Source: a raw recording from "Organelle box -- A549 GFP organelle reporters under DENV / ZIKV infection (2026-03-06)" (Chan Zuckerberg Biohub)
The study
Live A549 human lung adenocarcinoma cells, each well carrying one GFP-tagged organelle marker (six in all), are imaged every 6 h on a spinning-disk confocal in dengue-infected, Zika-infected and two uninfected control wells.

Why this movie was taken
It is one field of the Zika well (D4) with GFP-tagged ATG101, a marker for autophagosome formation sites. The collection allows organelle markers and cell shape to be compared across conditions; other fields of this well, dengue fields (C4) and controls (A4, B4) share marker, layout and fixed contrast. Left panel: GFP as a maximum projection, which may not span the whole cell depth, reduced in size, gamma 0.7; the brightest parts can saturate. Right panel: the same field in label-free phase, one plane. Scale 0.353 µm per pixel. Only 4 frames, at 0, 6, 12 and 18 h after the first; filming began a few hours after virus was added (exact delay and dose not given). No channel shows which cells are infected. Cells can move, divide or detach unseen between frames. Bleaching, drift and focus are uncorrected. The field was not chosen for what it shows and may be uneventful.

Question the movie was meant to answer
Does the distribution or brightness of GFP-ATG101, or the cells' shape and number, change over 18 h in a Zika-infected well, and if so how?

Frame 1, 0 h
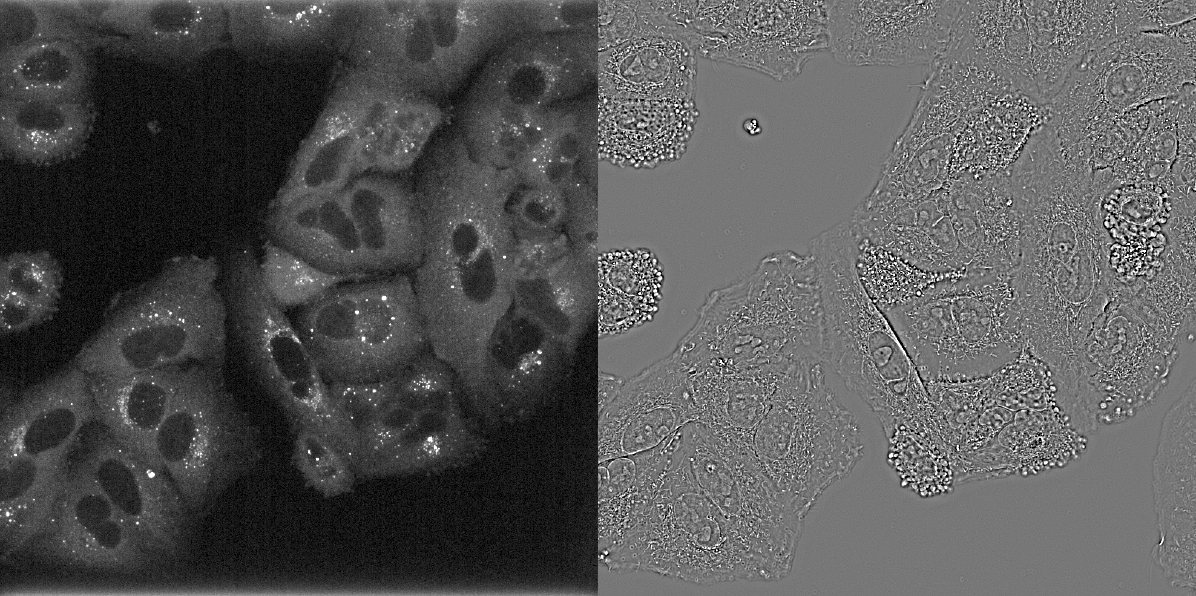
A549 cells, an epithelial-like lung carcinoma line, are growing here as flat islands separated by bare substrate. ATG101 is a subunit of the ULK1 initiation complex, where it binds and stabilises ATG13 alongside FIP200. In other work, nutrient-rich cells keep this complex largely dispersed in the cytosol with mTORC1 restraining it, whereas starvation or stress gathers it into puncta on ER-associated membrane, where autophagosomes begin. Zika replicates on remodelled ER and perturbs autophagy in other cells, so the experiment asks whether these initiation sites, or the cells themselves, change over 18 h.

At this first time point most ATG101 is cytosolic and largely excluded from nuclei, while nearly every cell also carries puncta, often clustered beside the nucleus. That fits ongoing basal initiation, but a still cannot give flux, and some spots may be tag aggregates or autofluorescent lysosomes. Puncta number and cytosolic level differ between neighbours, probably partly through expression and cell thickness.

Most cells are well spread, and some appear binucleate or have lobed nuclei. A minority are compact with densely beaded, bleb-like surfaces in phase, including a rounded pair within the right-hand island, suggesting stress or early death. Without an infection marker or an earlier frame, Zika cannot be assigned as the cause.

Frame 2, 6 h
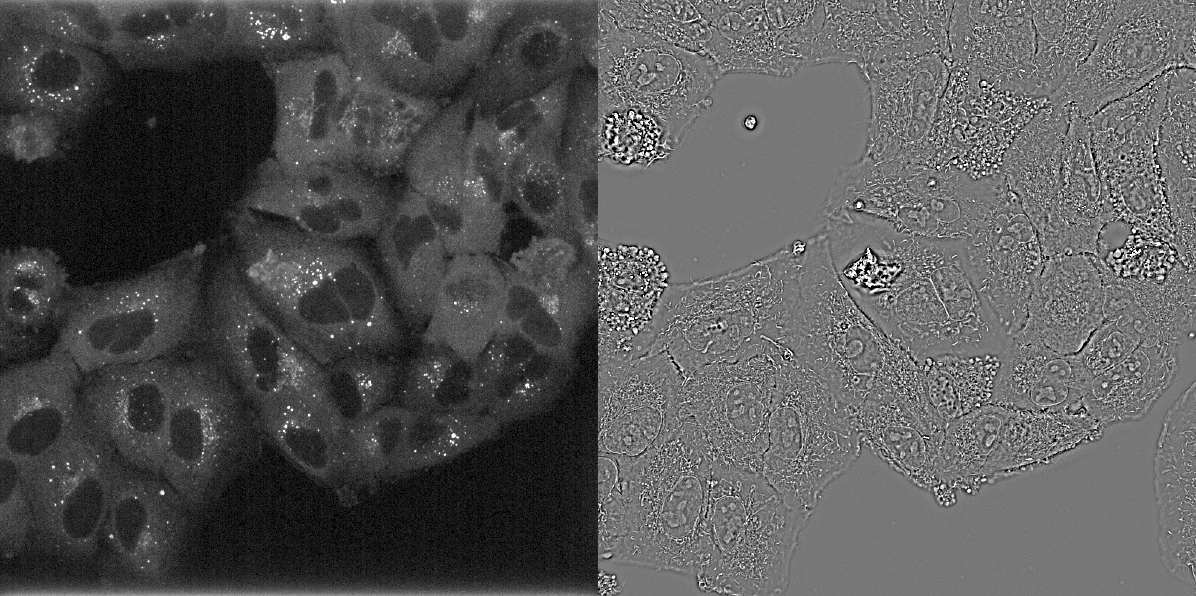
The monolayer has kept spreading and rearranging while individual cells have taken different paths. The two main islands now meet at a narrow bridge, and cells in the right-hand island have shifted too much to trace every one, so divisions cannot be confirmed. The wedge-shaped beaded cell in that island has probably collapsed into the crumpled, dense body now beside a binucleate neighbour, which suggests death, though not its route or cause. Beading changes in both directions: beaded cells along the island's lower margin now look flatter, whereas the beaded upper-left cell has probably rounded up into a smaller, densely beaded body beside a neighbour that has spread. Its ATG101 no longer outlines a nucleus and its juxtanuclear puncta are nearly lost. My earlier reading of beading as stress or early death was therefore too general: some such cells were probably just poorly spread.

ATG101 remains mostly cytosolic with juxtanuclear puncta, and puncta per unit cell area are nearly the same as at 0 h, so there is no field-wide shift toward initiation sites. Large puncta cluster between the binucleate cell's nuclei and the collapsed body, but projection may overlay the two cells, so local autophagy induction is unproven.

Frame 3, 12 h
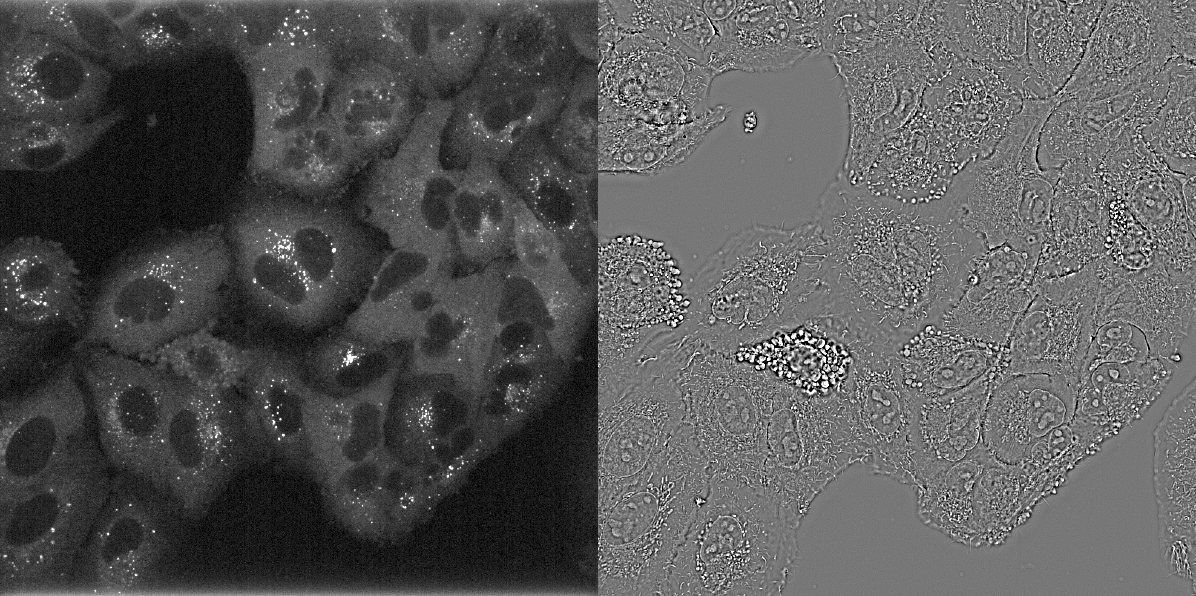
ATG101 puncta have become somewhat more frequent while the islands keep merging without broad cell loss. Puncta per unit cell area are up by roughly 15 to 30% since 6 h, unevenly between cells, although nearly all ATG101 is still cytosolic. More initiation would fit, as would slower turnover or tag aggregation.

The rounded, beaded upper-left cell has probably flattened and extended a process, so beading and rounding can be reversible. Other beaded cells persist, including one now at the junction between the islands. The crumpled body has left the binucleate cell's side; it may have detached, or moved and become that beaded cell, so my inference of its death is less secure.

The large binucleate cell, probably the same one as at 6 h, still has ATG101 puncta, now gathered between its more separated nuclei. They therefore probably belong to this cell, not the body. A cell below it has an intense juxtanuclear cluster, and puncta beside the paired nuclei of the left island have also increased.

Several cells contain multiple rounded ATG101-poor compartments, possibly lobed or fragmented nuclei, or vacuoles. One looked similar at 6 h. Abnormal division or Zika-associated vacuolation is possible, but neither is shown. Cytosolic ATG101 has not changed appreciably since 6 h.

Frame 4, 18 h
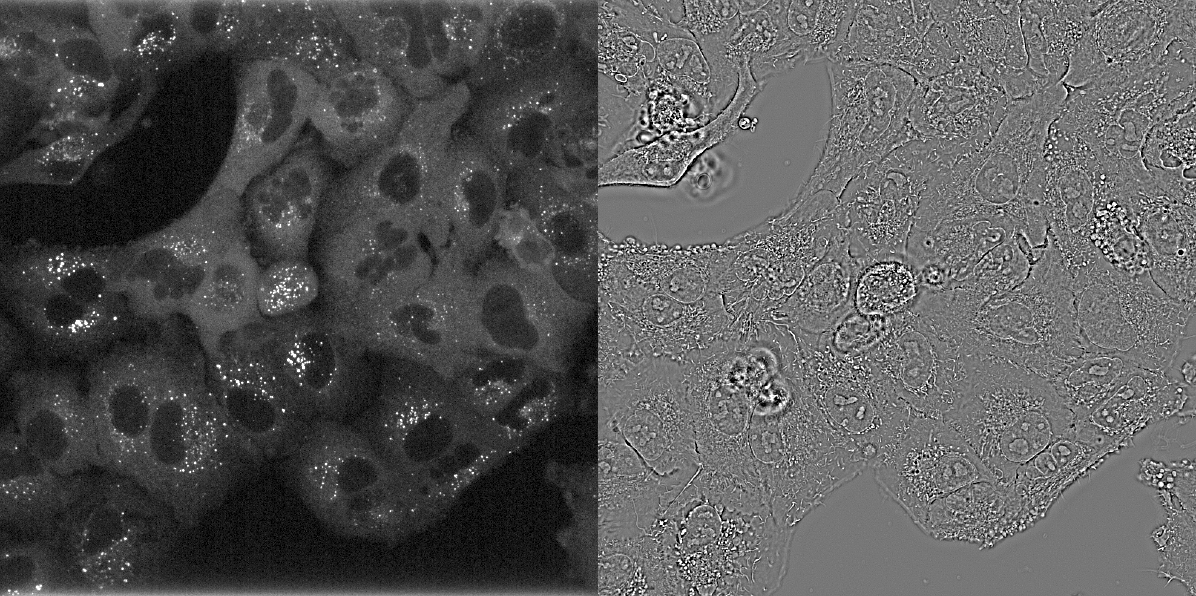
ATG101 puncta rise further across the field while the islands fuse and one or more cells have probably died. Puncta per unit cell area are up by another 20 to 40% since 12 h, and the rise includes cells that stayed flat, such as those around the left island's paired nuclei, so rounding alone does not explain it. Most ATG101 is still cytosolic. The change fits more frequent initiation, but slower turnover, aggregation or autofluorescent lysosomes could add spots too.

Cells stretch into a continuous concave margin around the remaining gap. The weakly ATG101-positive beaded cell at the island junction is gone; near its place lies a refractile clump with almost no GFP, probably its remains on top of the surviving binucleate cell. Detachment or a floating body landing there is also possible. The beaded left-edge cell has probably flattened, with bright puncta beside two nuclei; it already showed two ATG101-poor nuclear areas at 0 and 6 h, so no division is needed to explain them.

A newly compact, rounded cell, lying where the large binucleate cell was at 12 h and possibly that cell, has bright cytosolic ATG101 and dense puncta. Its thickness would concentrate both in projection. Mitosis is less likely than stress or detachment, because other cells repress ATG13 puncta during mitosis [PMC7138195]. A second refractile oval beside it has little GFP.

Lobed or multi-compartment nuclear regions persist. Nothing in this field shows which cells are infected.

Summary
ATG101 belongs to the ULK1 complex, which starts autophagosomes. From other work, the complex is mostly dispersed in fed cells and gathers on ER-associated membranes when autophagy is induced. Here ATG101 is mainly cytosolic and excluded from nuclei throughout, with puncta in most cells, often beside the nucleus. Puncta frequency is flat from 0 to 6 h, then rises at 12 h and again at 18 h. That fits more initiation, although slower turnover, stable aggregates or lysosomal autofluorescence could contribute.

Meanwhile the A549 islands spread and join, covering about 78% of the field at 0 h and 91% at 18 h. They touch by 6 h, rearrange at 12 h, and at 18 h form a largely continuous sheet with a concave margin around the remaining gap. Some beaded cells flatten, others round up or persist. A crumpled body at 6 h and a refractile, nearly GFP-free clump at 18 h suggest limited death, but neither cell's fate was followed.

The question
Yes, in part: ATG101 distribution changes modestly. Puncta per unit cell area rise about 1.4-fold over 18 h by a fixed threshold and up to 1.9-fold relative to local cytosol, unevenly between cells, while most of the protein stays diffuse. The typical cytosolic signal falls by about 10%, as it does in uninfected fields, so bleaching or thinning as cells spread is the likely reason. By the fixed threshold, two other Zika fields also gain puncta (1.3- and 1.5-fold), against 0.9- to 1.2-fold in three uninfected fields. Relative to cytosol the ranges are 1.7 to 1.9 and 1.1 to 1.5. The rise is thus larger in the Zika fields, but they come from one well and one uninfected field also rises, so this is an association. Zika activates AMPK-ULK1 signalling in hepatoma cells [PMC9667116], which makes a viral effect plausible but untested here.

Cell shape and arrangement clearly change, but islands also spread and fuse in the uninfected fields, so that is ordinary growth and migration. One or more cells are probably lost without broad depletion; edge crossing and unseen divisions prevent a reliable net count.

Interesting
1. Around two closely apposed nuclei in the left island, ATG101 puncta recur in every frame and grow from about 20 to 56, in cells that stay flat. ATG13 puncta last only about 3 minutes in other work [PMC7138195], so initiation may renew there increasingly often, or the spots may be stable aggregates or lysosomes. The increase is fairly certain, its meaning is not. Minute-scale imaging with FIP200, LC3 and LAMP1, plus a ULK1 inhibitor, would help.

2. Many cells appear binucleate or have multiple ATG101-poor compartments, from 0 h onward. Failed cytokinesis, lobed nuclei or vacuoles could explain them. Paired and lobed nuclei are also seen in uninfected fields, so they need not reflect Zika. DNA and lamin labels with counts per well would separate the causes.

3. Surface beading is not a one-way route to death: the upper-left beaded cell probably rounds up at 6 h and flattens by 12 h, whereas a cell across the lower gap, mostly smooth-edged until 12 h, is retracted and beaded at 18 h. Beaded cells occur in uninfected fields too, so reversible adhesion or cortical changes are likelier than infection. Membrane, caspase and viral-antigen labels could test this.

